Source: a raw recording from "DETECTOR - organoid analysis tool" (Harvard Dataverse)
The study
The authors test prime editing of CFTR mutations that cause cystic fibrosis in patient-derived cells. DETECTOR uses machine-learning models to analyse organoid responses in the forskolin-induced swelling assay. Forskolin raises cAMP, which opens CFTR channels if they are functional; open channels drive fluid into the organoid lumen.

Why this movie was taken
It is one of three complete example series (s09, s10, s11) from experiment 151, supplied with the tool. It shows living human organoids of donor line 426-CF, CFTR mutation L227R (intestinal or rectal origin is inferred, not stated). Whether this well was edited, given CFTR modulators or was a control is not recorded. Single-panel greyscale low-magnification brightfield, no fluorescent marker; 512 x 512 pixels, pixel size unknown. 13 frames, 10 min apart, 0 to 120 min; forskolin (dose unknown) was added at about 0 min. Times come from the README and assay scheme, not from per-frame timestamps. There is one image per time point and no untreated period is described. Contrast is fixed; no registration or illumination correction was applied.

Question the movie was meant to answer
Do the organoids in this well change in size after forskolin, and if so, how much, when and how uniformly?

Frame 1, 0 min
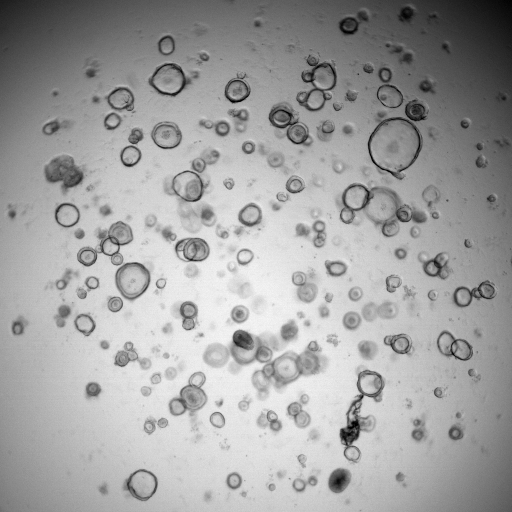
These are human epithelial organoids, probably intestinal or rectal, held at different depths, presumably in a gel. Each is a closed shell of epithelium around a lumen. In intestinal organoids the apical membrane, where CFTR sits, normally faces inward. Forskolin activates adenylyl cyclase, cAMP rises, and protein kinase A phosphorylates CFTR so that ATP can gate it open. Chloride and bicarbonate then enter the lumen, sodium and water follow, and the shell stretches. Swelling therefore reports whether working CFTR reaches the apical surface. L227R puts a charged arginine into a membrane-spanning helix, which would be expected to disrupt folding and trafficking, so unrepaired organoids should swell little. This well's treatment is unrecorded.

At about the time of forskolin addition, the population is mixed. Many organoids already enclose a clear lumen: the largest are thin-walled cysts, while many smaller ones keep a thick wall around a narrow cavity. A few are dark and compact with no visible lumen, probably dense or dying tissue, and some lumens hold central material, perhaps shed cells. Open lumens before stimulation could reflect residual or restored CFTR activity, or CFTR-independent fluid accumulation; one frame cannot separate these. This frame is the size baseline, and blurred organoids out of focus give less reliable outlines.

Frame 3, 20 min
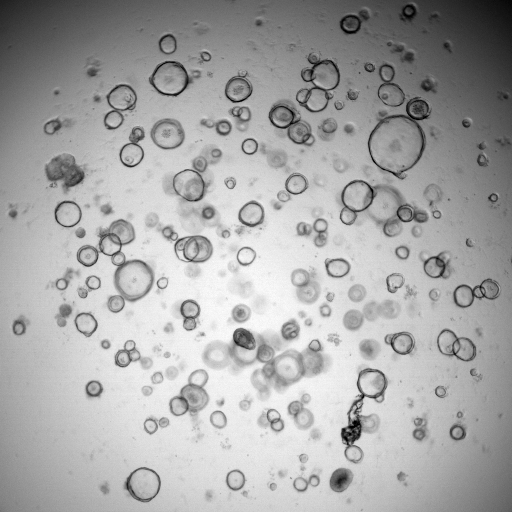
The organoids are secreting fluid into their lumens. Swelling is already visible at 10 min and continues to 20 min, far too fast for cell division. By eye, many clear cysts widen by roughly 8-15%, and some small thick-walled organoids by nearer 20%. Their walls look thinner as the lumen opens, although some shells also come into sharper focus. Several angular outlines become round and smooth, as expected when luminal pressure stretches a slack epithelium.

The likely cause is cAMP-driven chloride and bicarbonate secretion, with water following. In intestinal organoids, rapid forskolin swelling depends largely on CFTR, so working channels probably reach the apical membrane here. That is more than unrepaired L227R would be expected to allow, but without a control the movie cannot show whether editing, a modulator or another pathway is responsible.

The response is widespread but uneven: the dense body and dark lobed clump barely change, consistent with tissue lacking a sealed, fillable lumen.

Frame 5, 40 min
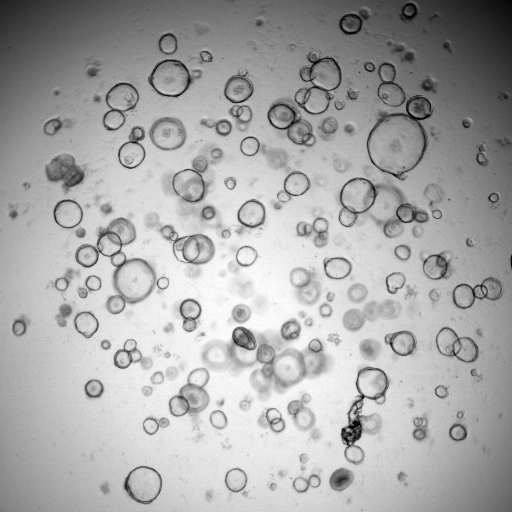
The organoids keep secreting, and swelling has not reached a plateau by 40 min. By eye, many well-focused cysts widen by another 6-12% in diameter, spread over both 10-minute steps. For a roughly spherical cyst, 10% more diameter means about a third more volume, so fluid entry remains substantial. This fits sustained cAMP signalling that keeps apical anion channels open, while tight junctions hold the fluid in and the epithelium stretches. The cysts get rounder and none visibly collapses.

The response still varies. The largest cyst gains only about 6% in width, though its greater volume makes that a large amount of fluid, while several tiny shells and the dark lobed clump hardly change. The dark oval organoid in the central cluster now shows a paler interior, and a folded neighbour also clears. Both are probably opening narrow lumens, although a focus change could contribute. Dark, compact organoids are therefore not all inert or dying.

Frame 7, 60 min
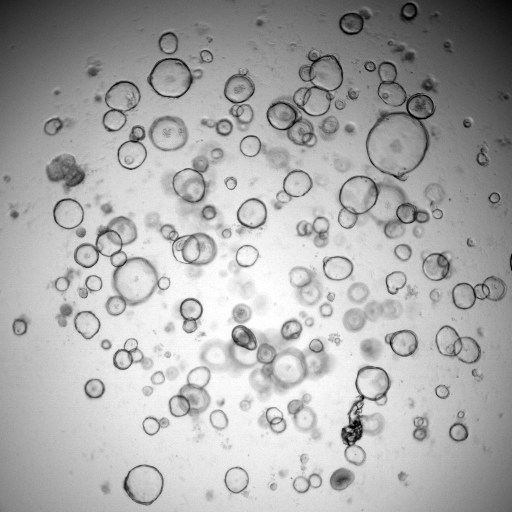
The organoids are still filling at 60 min, and no cyst has visibly burst or deflated, so fluid entry still exceeds leak and absorption. Many clear cysts widen by another 6-9%, split between both 10-minute steps. That is a smaller percentage than before but not a plateau: for a roughly spherical cyst the added volume is about as large as in each earlier 20 minutes, so net secretion has not clearly weakened. The largest cyst again gains the least in proportion, about 4%, yet its diameter grows by roughly the same distance as several medium cysts. This would fit similar net secretion per area of epithelium, since the same flux makes a smaller percentage change in a bigger sphere. Its modest percentage therefore need not mean weaker CFTR activity.

The dark oval organoid in the central cluster now shows clearer pale spaces inside its thick wall, strengthening the lumen-opening reading. A small crumpled organoid near the upper-left cysts also rounds up, probably as pressure unfolds its wall. The notched organoid keeps its indentation but widens about as much as its neighbours, so it is pumping too. The lobed clump hardly changes, and the dense body keeps its size while its dark core lightens a little.

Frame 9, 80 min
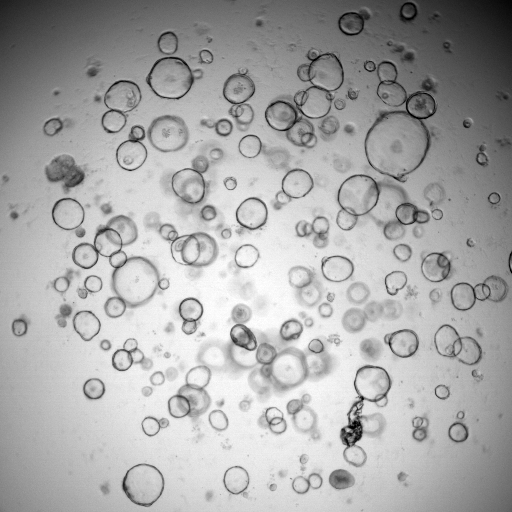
Most organoids are still taking in fluid, and many clear cysts widen by another 5-7% over both 10-minute steps, with no plateau. One small thin-walled cyst among the upper-right group fails, though: after growing to 60 min it loses about 30% of its outlined area by 70 min and stays small, its outline slack and uneven against a neighbour that keeps swelling. A local breach of the wall or its junctions is probable, though no tear is visible. The upper-left cyst with internal material has also stopped growing while the cyst below it widens, so leak or absorption there may now match secretion.

Elsewhere 6% more diameter means nearly a fifth more volume, added to larger cysts, so net secretion has not clearly weakened. With cell number effectively fixed, each cell is probably pumping about as much as before, while the flattened wall spreads that flow over more area.

The largest cyst gains about 4%, the low end in percentage, but its diameter grows by as much as other large cysts. The dark oval organoid lengthens by roughly 7-10% as its pale spaces open, so its thick wall does not prevent filling. The notched organoid widens about 7%, an ordinary response. The lobed clump stays inert. The dense body turns in place and its core lightens without swelling.

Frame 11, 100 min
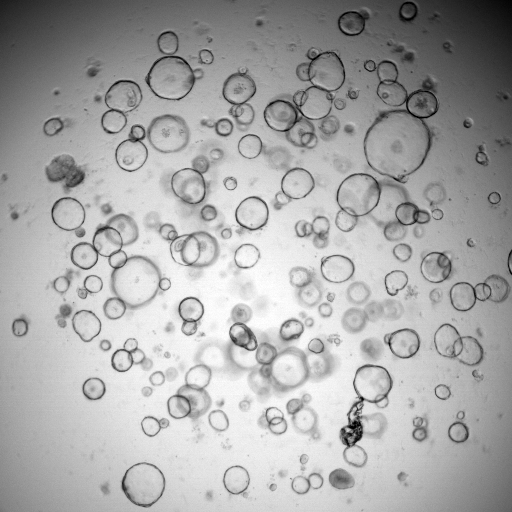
The organoids are still secreting at 100 min, but their proportional growth keeps slowing. Many clear cysts widen by about 4-5%, over both 10-minute steps, so their volume still rises by roughly 12-16%. The volume added is close to that of each earlier 20 minutes. Net inflow therefore remains substantial, and the falling percentage mostly reflects larger starting volumes rather than loss of CFTR activity or cAMP signalling.

The epithelium probably makes room mainly by flattening its cells, as division is too slow. Rims stay continuous and no further cyst visibly deflates, so most junctions are probably still holding fluid. The small collapsed cyst among the upper-right group hardly refills, and the upper-left cyst with internal material holds its size without growing, so in these two, loss roughly balances secretion.

The largest cyst gains about 3%, at the low end again. Several tiny shells hardly change, although equal secretion per area should swell them most in percentage terms, so size alone cannot explain the variation; small gains are also hardest to see. The dark oval organoid lengthens slightly around its pale interior, and the notched organoid widens by about 4%, close to the typical cyst. The lobed clump remains inert, and the dense body goes on losing its dark core without enlarging.

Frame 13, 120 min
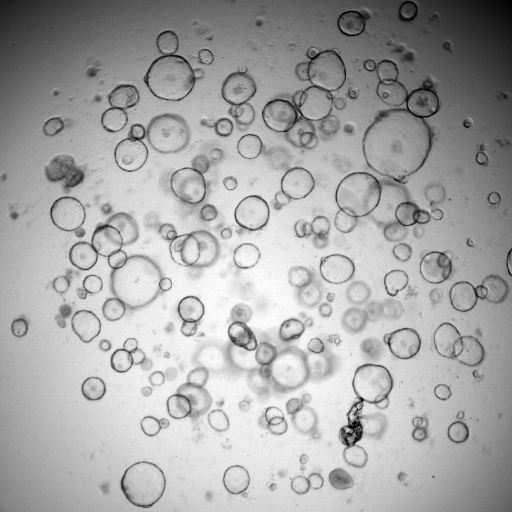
Most organoids are still secreting, but three more now lose fluid faster than they gain it. A small cyst wedged between two right-hand organoids lost about half its outlined area between 100 and 110 min, then barely recovered. The upper-left cyst with internal material held its size to about 110 min, then lost between a quarter and a third of its area by 120 min, its wall turning crumpled and thicker. A thin-walled cyst in the lower-left cluster lost about 40% in that same step, having grown until then.

The wall or its junctions probably gave way under pressure, letting fluid escape and the stretched epithelium recoil. Each loss falls within a single 10-minute step, and nearby cysts keep swelling, so a loss of forskolin signalling is less likely. No tear is visible.

Many intact cysts widen another 3-4%, and only a few have nearly stopped, so there is still no general plateau. Over two hours, a typical clear organoid gained about 55% in outer diameter, unevenly. That supports functional apical CFTR, though the source of rescue remains unproven. Deflated cysts can make total area understate secretion. The lobed clump remains inert. The dense body has lost most of its dark core but has not enlarged, so it is changing inside without net swelling.

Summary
These closed epithelial shells work as small fluid pumps. Forskolin raises cAMP, and protein kinase A then opens CFTR in the apical membrane, which normally faces the lumen in intestinal organoids. Anions enter the lumen, sodium and water follow, and tight junctions hold the fluid in.

At 0 min many organoids already had open lumens, while others were thick-walled, angular or dense. Swelling was visible by 10 min, and diameters grew fastest in the first 40 min, as walls thinned and slack shells rounded up. The typical gain per 20 minutes fell from about 13% to 10, 7, 6, 4 and finally 4%. Treated as spheres, however, the cysts added almost the same volume in each interval, so secretion per organoid barely declined. The slowing is mainly geometric: the same flow stretches a larger sphere less. Only a few cysts came close to a plateau.

Four cysts deflated, each within one 10-minute step: one between 60 and 70 min, one between 100 and 110 min, and two between 110 and 120 min. Neighbours kept their fluid, so the failures were probably local. The lobed clump barely changed throughout.

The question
Yes, most organoids with a lumen swell. The movie answers this clearly for direction and timing, and well for amount in sharply outlined organoids. Comparing 0 with 120 min, 31 traced organoids gained about 55% in outer diameter at the median, half of them between 49 and 64%, roughly a 3.7-fold volume. The largest gained about 32%, slightly more than doubling its volume, and a few small thick-walled ones gained 85-110%. The response is widespread but uneven. Blur and overlap limit the rest, and thick walls make starting outlines less certain. The rapid response suggests working apical CFTR. Open lumens before forskolin fit that: in organoids with rare CF genotypes, lumens filled under 10% of organoid area without modulators (PMC10572896). But without an untreated period, CFTR inhibitor or matched control, the movie cannot prove this or identify the cause of rescue; both sibling wells of this line also swell.

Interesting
1. Deflation was confined to a few cysts and began by 70 min. The one with internal material had stopped growing at about 60 min, long before it collapsed, whereas the others grew until they failed. Wall or junction failure under pressure is probable; I am confident of the shrinkage, less so of its cause. Faster imaging with a luminal dextran and labelled junctions would show whether fluid escapes through a break.

2. Some dark organoids cleared. The central oval one opened pale spaces and lengthened by roughly 40%, much like the clear cysts. The dense body near the lower edge lost its dark core and turned in place without enlarging. They may be opening collapsed lumens or losing dense contents. I am fairly sure for the first and unsure for the second, where rotation or focus could contribute. Z-stacks with membrane and viability dyes, with and without a CFTR inhibitor, would test this.

3. Similar-sized organoids swelled differently. Mixed editing, if this well was edited, could cause this, as could differences in cell type, wall stiffness or sealing. The variation is clear, but its cause is unknown. Tracking each organoid, then genotyping it and staining for CFTR, would separate these explanations.

